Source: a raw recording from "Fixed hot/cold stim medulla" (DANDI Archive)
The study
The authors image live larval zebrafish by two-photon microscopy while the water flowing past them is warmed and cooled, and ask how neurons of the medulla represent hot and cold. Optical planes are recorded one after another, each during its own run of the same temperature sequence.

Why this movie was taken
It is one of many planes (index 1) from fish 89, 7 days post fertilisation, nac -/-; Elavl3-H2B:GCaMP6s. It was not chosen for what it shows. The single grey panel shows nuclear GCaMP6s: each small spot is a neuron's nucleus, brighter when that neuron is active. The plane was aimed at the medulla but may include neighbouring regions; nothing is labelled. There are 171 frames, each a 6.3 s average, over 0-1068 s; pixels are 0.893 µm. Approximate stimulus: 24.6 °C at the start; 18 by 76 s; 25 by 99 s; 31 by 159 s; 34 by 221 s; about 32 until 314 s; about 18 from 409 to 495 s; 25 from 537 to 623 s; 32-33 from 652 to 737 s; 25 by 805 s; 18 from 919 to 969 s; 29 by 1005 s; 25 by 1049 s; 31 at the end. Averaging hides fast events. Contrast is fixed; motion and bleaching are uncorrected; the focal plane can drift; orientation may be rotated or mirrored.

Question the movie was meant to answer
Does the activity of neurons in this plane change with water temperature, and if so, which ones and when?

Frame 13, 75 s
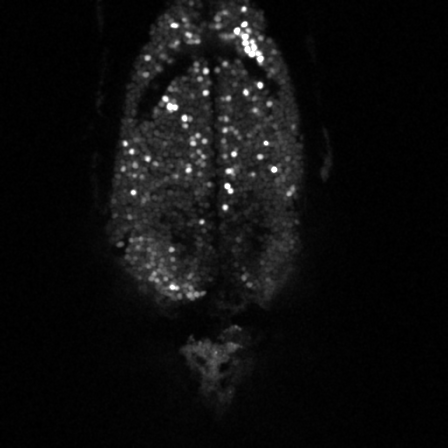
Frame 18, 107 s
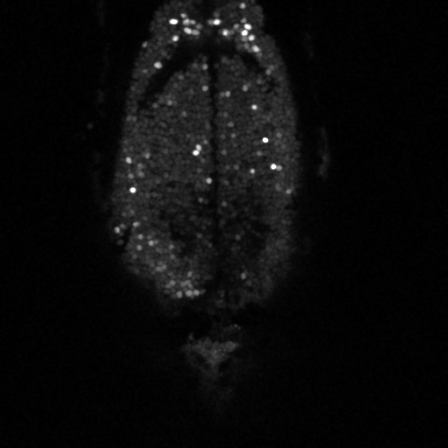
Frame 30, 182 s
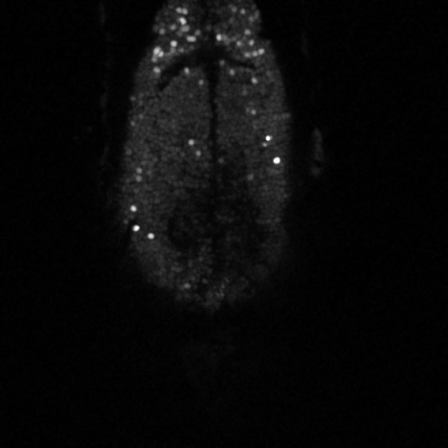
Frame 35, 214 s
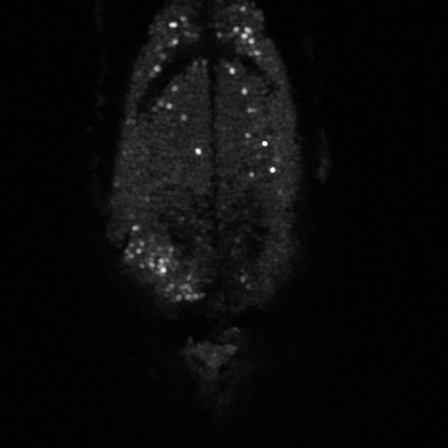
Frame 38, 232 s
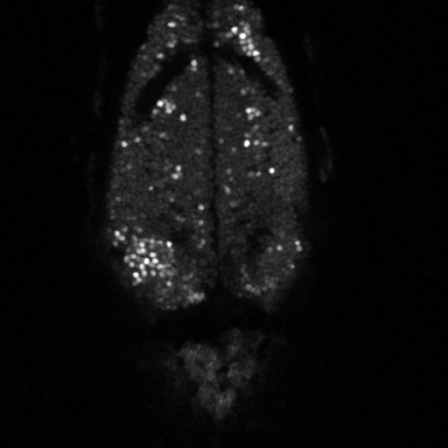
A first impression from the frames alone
Cold recruits the same midline neurons in a repeated order, with one half leading the other. In all three coolings an adjacent pair in the cluster half is among the first strong midline cells (57 s; 364 s; already by 823-880 s). A single neuron farther from the dark band in that half joins later (absent 57, bright 75 s; absent 396, bright 427 s; absent 880, bright 911 s). Counterparts in the gap-group half come on last (mainly 88 s; 427-452 s; by 911 s). The lag between halves is tens of seconds in the second cooling. The background stimulus bathes the whole fish and gives no reason for a side difference. Graded cold thresholds, slow build-up or lateralised arousal could each produce it. A brief bilateral flash near 38 s is an exception, and a tilted plane could mimic side differences.

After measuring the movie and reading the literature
Late cold-active midline hindbrain neurons, not one-sided
When the water cools, some midline hindbrain neurons of this larval fish switch on early and others join later, but the late ones are equally common on both sides and the exact order changes between coolings.

Tests that came out against the claim come first. A fixed lead of one half needs an order that repeats, a side imbalance among late cells, and freedom from focus drift. The order does not repeat: in the third cooling left neuron L3 precedes the right single, and in the first left neurons flash at 31-43 s before it. Side imbalance is absent: automatically detected late midline cells are 7 right and 7 left, early 3 and 3, and five other movies show none (Fisher p 0.20-1.0). Focus drift is large and tied to temperature, with a step at 433-452 s over several left onsets. Matched ramps and behaviour cannot be tested here.

What the reader saw is partly real. An adjacent right-hand pair is early in each cooling (25.6 °C in the second), a right single is late (70, 419, 896 s), and in the second cooling five left neurons start at 422-443 s, after the floor at 17.6 °C. Focus is not the whole cause: at 62 s the left tissue matches the later plateau (0.88) while its neurons are dark, and at 427 s it matches frames where they had been bright.

Against my reading: the 13 hand-picked cells lean (late 2R/5L, early 5R/1L, p=0.10), and the right single precedes its approximate left mirror L5 by 24 s, then 2 s, the latter below the 6.3 s frame. The other mirror comparison, R6 against L1/L2, goes the opposite way. A strict midline test gave 380 versus 433 s in the second cooling (p=0.085) but equal medians in the third.

My reading is that early and late cold-active neurons intermingle on both sides, and that the eye met an early pair on one side. In this plane the late set has no fixed threshold: 10 of 10 late cells with a measurable onset start at least 1 °C warmer in the third cooling. This does not generalise: 6/17, 13/17 and 6/13 in planes 0, 9 and 16; fish 94 has no late cells, fish 62 has 22 but only 2 with a third onset. Dependence on thermal history or time in the cold is therefore inference, and differing focus between coolings could contribute.

Nearest opened work is PMC10171858, where cold lengthens persistence of antiphase hindbrain activity; here both sides stay on together in sustained cold and mostly switch off together. No source paper was found, and the searches found no report of early and late cold recruitment.

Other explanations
1. Focus drift or a tilted plane creates the lag. For: drift is large and temperature-linked; focus step at 433-452 s overlaps several left onsets. Against: matched-focus frames with silent left cells at 62 s; L3/L4 visible at 81-94 s in a focus similar to 427 s. It could also contribute to the 10 of 10 warmer onsets, since focus differed between coolings 2 and 3. Contributor to lags about 40%; whole cause about 12%.
2. A true lateral lead of one half. For: hand-picked late 2R/5L vs early 5R/1L (p=0.10); R3 before L5. Against: automatic late 7R/7L; R6 after L1/L2; cooling 3 within about 12 s; no side imbalance in 5 other movies. About 8%.
3. Fixed graded cold thresholds. For: early cells' median onset is similar in coolings 2 and 3 (21.9 vs 21.7 °C whole plane), and 22 of 57 late cells in fish 89 do not shift by 1 °C. Against: 10 of 10 late cells in this plane shift. About 15%, more in other planes.
4. Internally generated left-right state or swim/arousal bouts. For: in cooling 1 left L4/L5 rise as the right pair falls; transient co-activations at about 333 s (R4, R6, L1, L2) and 829-841 s. Against: in sustained cold both sides stay on together and switch off together (508-515, 980-998 s for most cells). No behaviour record. About 10%.

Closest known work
Nearest opened: PMC10171858 (passages): light-sheet imaging of the ARTR hindbrain circuit at steady 18-33 °C. Same: larval zebrafish hindbrain, left and right populations, temperature changes slow dynamics (persistence longer when cold). Different: steady temperatures and antiphase alternation, not cold-evoked sustained activity or recruitment order. Left as new: early and late cold recruitment on both sides during ramps.

PMC5608914 (passages opened): hindbrain oscillator, antiphase left/right, period about 20 s, visual and saccade related; temperature only a future question.

PMC4841782 (abstract only): ARTR and turn sequences; no cooling.

From memory, not opened and not used as a test: heat-response typing across the larval zebrafish brain with differing dynamics among cells.

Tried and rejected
- Left-right onset test over all cold nuclei in five movies: nothing at p<0.05. The strict set recovers the visible cooling-2 lag (380 vs 433 s); the broad set dilutes it.
- Late/early by side in six movies: no imbalance. The hand-picked cells do lean (p=0.10), a selection effect that I could not remove from one slice.
- History shift of the late set: 10/10 here, but 6/17, 13/17, 6/13 in planes 0, 9, 16, so I do not claim it beyond this plane.
- Rank-order repeatability: low here; higher in plane 16 (0.25-0.71 whole plane) and, coolings 2-3, plane 0 midline (0.78-0.81, n6-12), so a partly stable order may exist elsewhere.
- Texture matching of this plane's cold-2 plateau to plane 0: best 0.60-0.64, too poor to match neurons.
- Not runnable: matched ramps, behaviour, focus-corrected volumes, raw 2.4 Hz frames.

